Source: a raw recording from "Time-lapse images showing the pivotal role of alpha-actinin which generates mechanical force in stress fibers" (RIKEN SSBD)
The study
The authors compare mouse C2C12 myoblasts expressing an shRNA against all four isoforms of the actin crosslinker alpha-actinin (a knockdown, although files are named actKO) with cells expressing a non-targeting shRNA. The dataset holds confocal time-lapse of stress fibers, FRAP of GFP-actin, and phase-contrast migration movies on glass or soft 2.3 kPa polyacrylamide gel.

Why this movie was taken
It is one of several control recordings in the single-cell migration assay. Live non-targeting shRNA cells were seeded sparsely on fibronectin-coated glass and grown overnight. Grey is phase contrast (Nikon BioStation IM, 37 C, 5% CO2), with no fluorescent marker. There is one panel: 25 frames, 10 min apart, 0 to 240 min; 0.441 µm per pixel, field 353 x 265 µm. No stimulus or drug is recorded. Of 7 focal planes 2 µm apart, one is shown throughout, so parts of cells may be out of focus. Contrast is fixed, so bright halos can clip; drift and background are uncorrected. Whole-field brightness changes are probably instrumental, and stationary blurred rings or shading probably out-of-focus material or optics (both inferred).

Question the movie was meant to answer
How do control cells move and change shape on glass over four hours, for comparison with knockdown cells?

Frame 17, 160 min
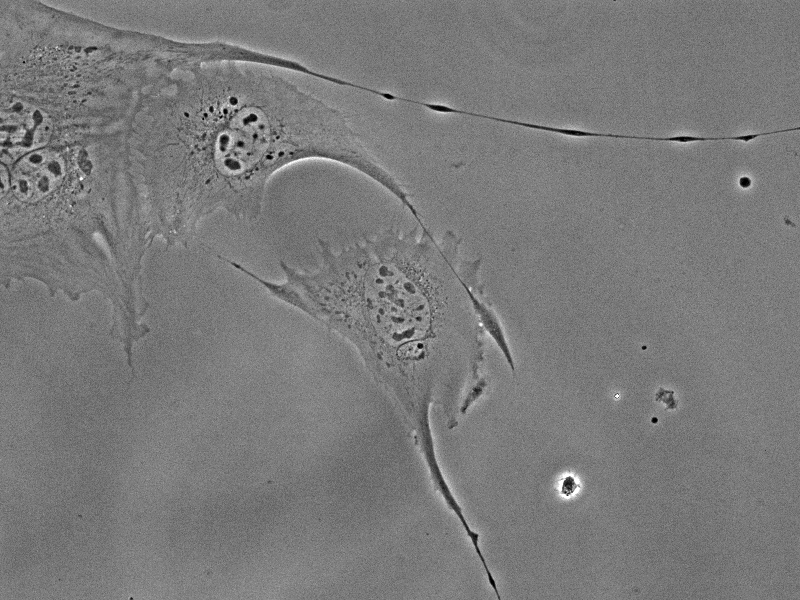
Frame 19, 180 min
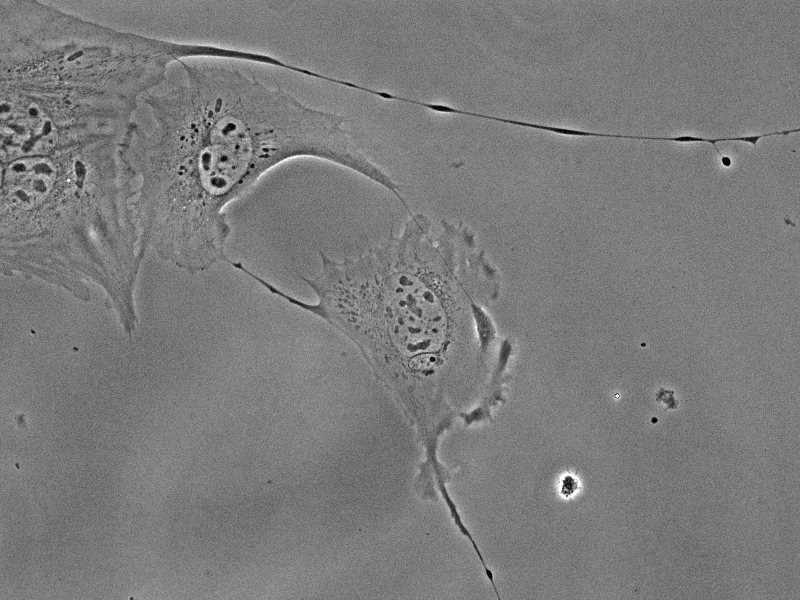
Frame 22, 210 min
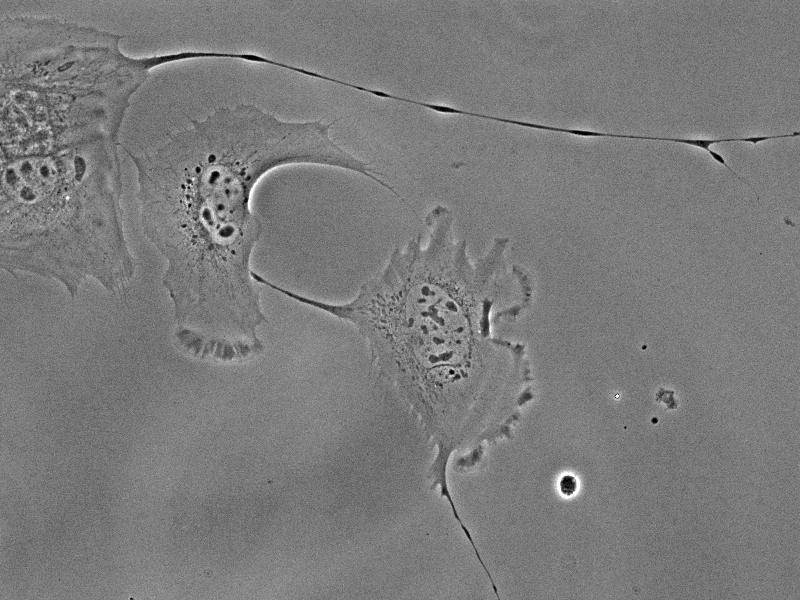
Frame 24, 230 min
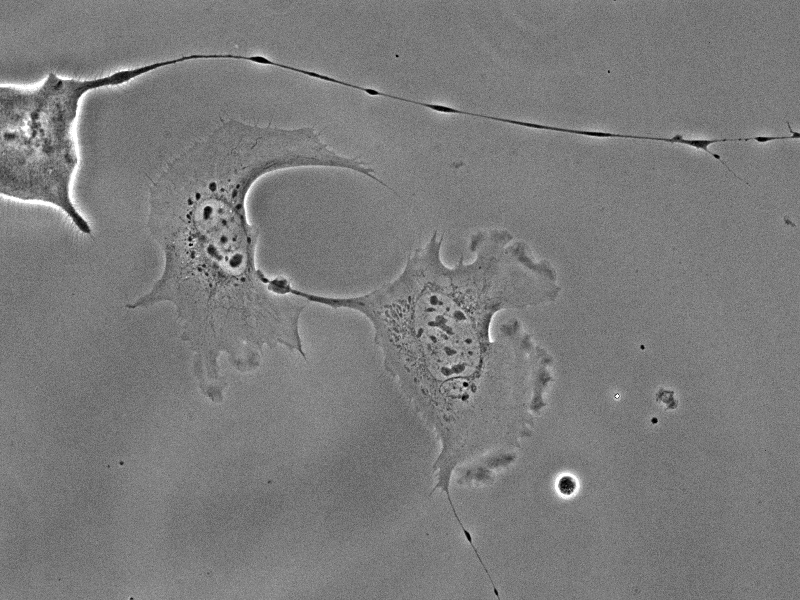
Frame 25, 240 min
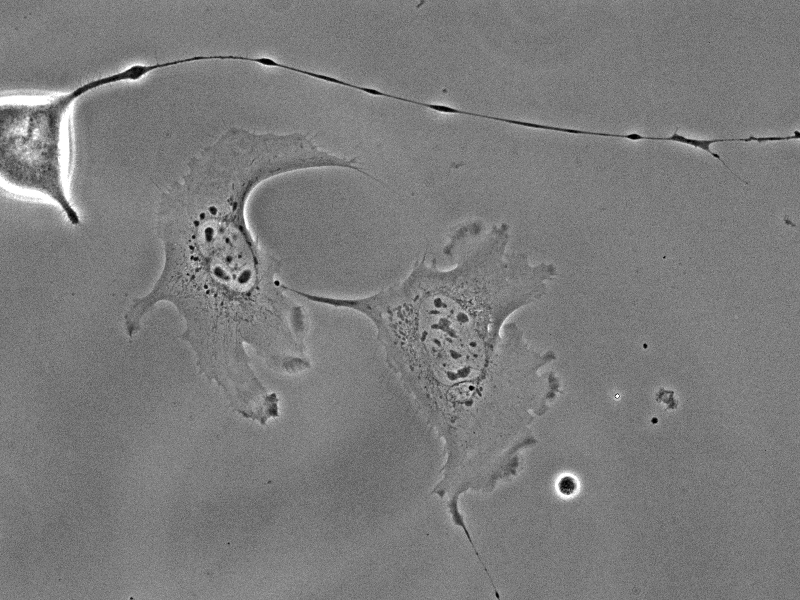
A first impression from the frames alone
Two nuclei in one cytoplasm lose interphase texture at different times, before rounding. Seen: the upper visible nucleus turns granular by about 190–200 min, while the lower one keeps distinct nucleoli to 210 min; by 220 min neither shows clear nucleoli and the margins have drawn in. Known: mitotic entry activity is diffusible and nuclei sharing cytoplasm usually enter nearly together. Inference: a 10–20 min lag could mean asynchronous prophase, unequal replication state or partly separate cytoplasms. The changes also precede rounding, which favours mitosis over simple detachment.

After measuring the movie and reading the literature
Neighbouring nuclei in one cell prepare to divide separately
In one large mouse muscle precursor cell that appears to hold at least three nuclei, one nucleus lost its nucleoli and filled with thread-like material while the nucleus touching it still looked at rest; ten minutes later neither looked at rest and the cell was pulling in to round up.

What cannot be tested comes first. This is one cell in one phase-contrast plane. DNA, nuclear envelope and cytoplasmic continuity were not imaged, division was not seen, and none of five other movies held a comparable cell. The claim is limited to this cell.

A large control myoblast at the left edge begins with three tightly packed nuclei. By 180 min two remain usefully visible, pressed together. Both have large dark nucleoli at 190 min. At 200 min the upper nucleus becomes coarse; at 210 min it is full of threads without clear nucleoli, while its neighbour keeps four nucleoli and a smooth interior. At 220 min neither is recognisable, dark clumps lie in both places and the margin has drawn in; the cell rounds by 230-240 min.

The nucleolar fraction in the upper nucleus falls from 0.132 at 190 min to 0.005 at 210 min; the lower goes from 0.088 to 0.116, then 0.018 at 220 min. Shifted regions do not overlap at 210 min, and nuclei in two other cells stay nearly constant. Some measures disagree: a looser threshold (100) and texture outside nucleoli do not separate the nuclei. They count threads as well as nucleoli. Fine texture argues against blur but is no proof of chromosomes. One fixed plane and contrast were used, so a plane switch is excluded, but nucleoli at another height are not.

The positive control is one mononucleate knockdown cell. Its nucleoli are gone by 110 min, its border by 130 min while spread; a plate is seen at 140 min and cleavage at 150 min. The multinucleate cell follows that order as far as it is visible, so mitotic entry is the best reading.

The nuclei therefore appear to have begun prophase 10-30 min apart and lost interphase form together. The lower nucleus passed from nucleoli to unrecognisable within one 10 min interval. This fits being swept in by shared mitotic activity, but a quick normal prophase is equally possible. One cytoplasm is inferred from the co-moving cluster and a single retracting outline; a hidden boundary is the main rival. Why the upper nucleus led is unknown.

The probable source paper could not be opened; the record concerns stress fibres and migration. Asynchronous nuclei sharing cytoplasm, with the laggard forced to condense, are known from fused cells in PMC6721583. What is left is a single unprovoked live example with a bounded lag: a new case of a known kind.

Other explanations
1) Separate, overlapping or narrowly joined cells (about 0.15). For: a dark seam between the nuclei continues into streaks to the right. Against: the nuclei move as one tight cluster for 3 h, the streaks run parallel to other fibres, and one outline retracts as both nuclei change. Not excluded without a membrane marker.
2) Cell death or detachment (about 0.06). For: division is not seen. Against: no blebbing; nuclear change precedes retraction, in the control's order.
3) Defocus or overlap (about 0.03). Against: neighbour and other cells stay sharp at 210 min.
4) Lower nucleus slid out of view at 220 min (about 0.05). Against: a nearby dark body moved only from x=79 to 77 px and clumps occupy the place. This would remove the catch-up claim but not the 210 min difference.
5) Within asynchrony: a quick normal prophase or forced early condensation in the lower nucleus; 10 min sampling cannot separate them.
Processing: one fixed focal plane and one fixed contrast are shown, with no averaging or projection over time. A plane switch cannot produce the change in one nucleus only. A single plane could hide nucleoli at another height in the upper nucleus; the unavailable planes leave this open, though threads appear in their place.

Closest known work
Nearest opened: PMC6721583. Fused multinucleate CHO cells and micronucleated lymphocytes hold nuclei in different phases; when one enters mitosis the others are forced to condense. Same: asynchronous nuclei sharing cytoplasm. Differs: induced fusion or irradiation, cytogenetic scoring rather than live timing. Left as new: one unprovoked live example in an untreated control myoblast, with a bounded lag.
PMC9957731 (passages): in polyploid giant cancer cells all nuclei are synchronised at prometaphase after envelope breakdown; one nucleus is briefly out of step in endo-G1. Differs: cancer organoids, no prophase lag in the passages read.
PMC2669054 (passages): time-lapse of sarcoma cells becoming multinucleate, with nucleolus and membrane lost in prophase; passages read concern mononuclear cells.
PMC5177773 (passages): giant cell cycle; no prophase timing match.
PMC13434721 (opened): no match for multinucleate cells.
From memory, not read: classical cell-fusion work by Rao and Johnson. All ten searches are spent and older literature is under-covered.

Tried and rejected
Texture outside nucleoli and a looser darkness threshold of 100 did not separate condensing from interphase nucleus; thresholds 70-85 did. The fine-texture ratio is not specific to mitosis. Brightness change was rejected (field mean 122.8-123.7, frames 20-25). The rounded cell in Fig7E_NTonGlass_0203_11 had no interpretable nuclei and was not used. A guessed paper id opened an unrelated paper. The first version of this report left the positive-control file name open; it is Fig7E_ACTKDonGlass_0203_14.

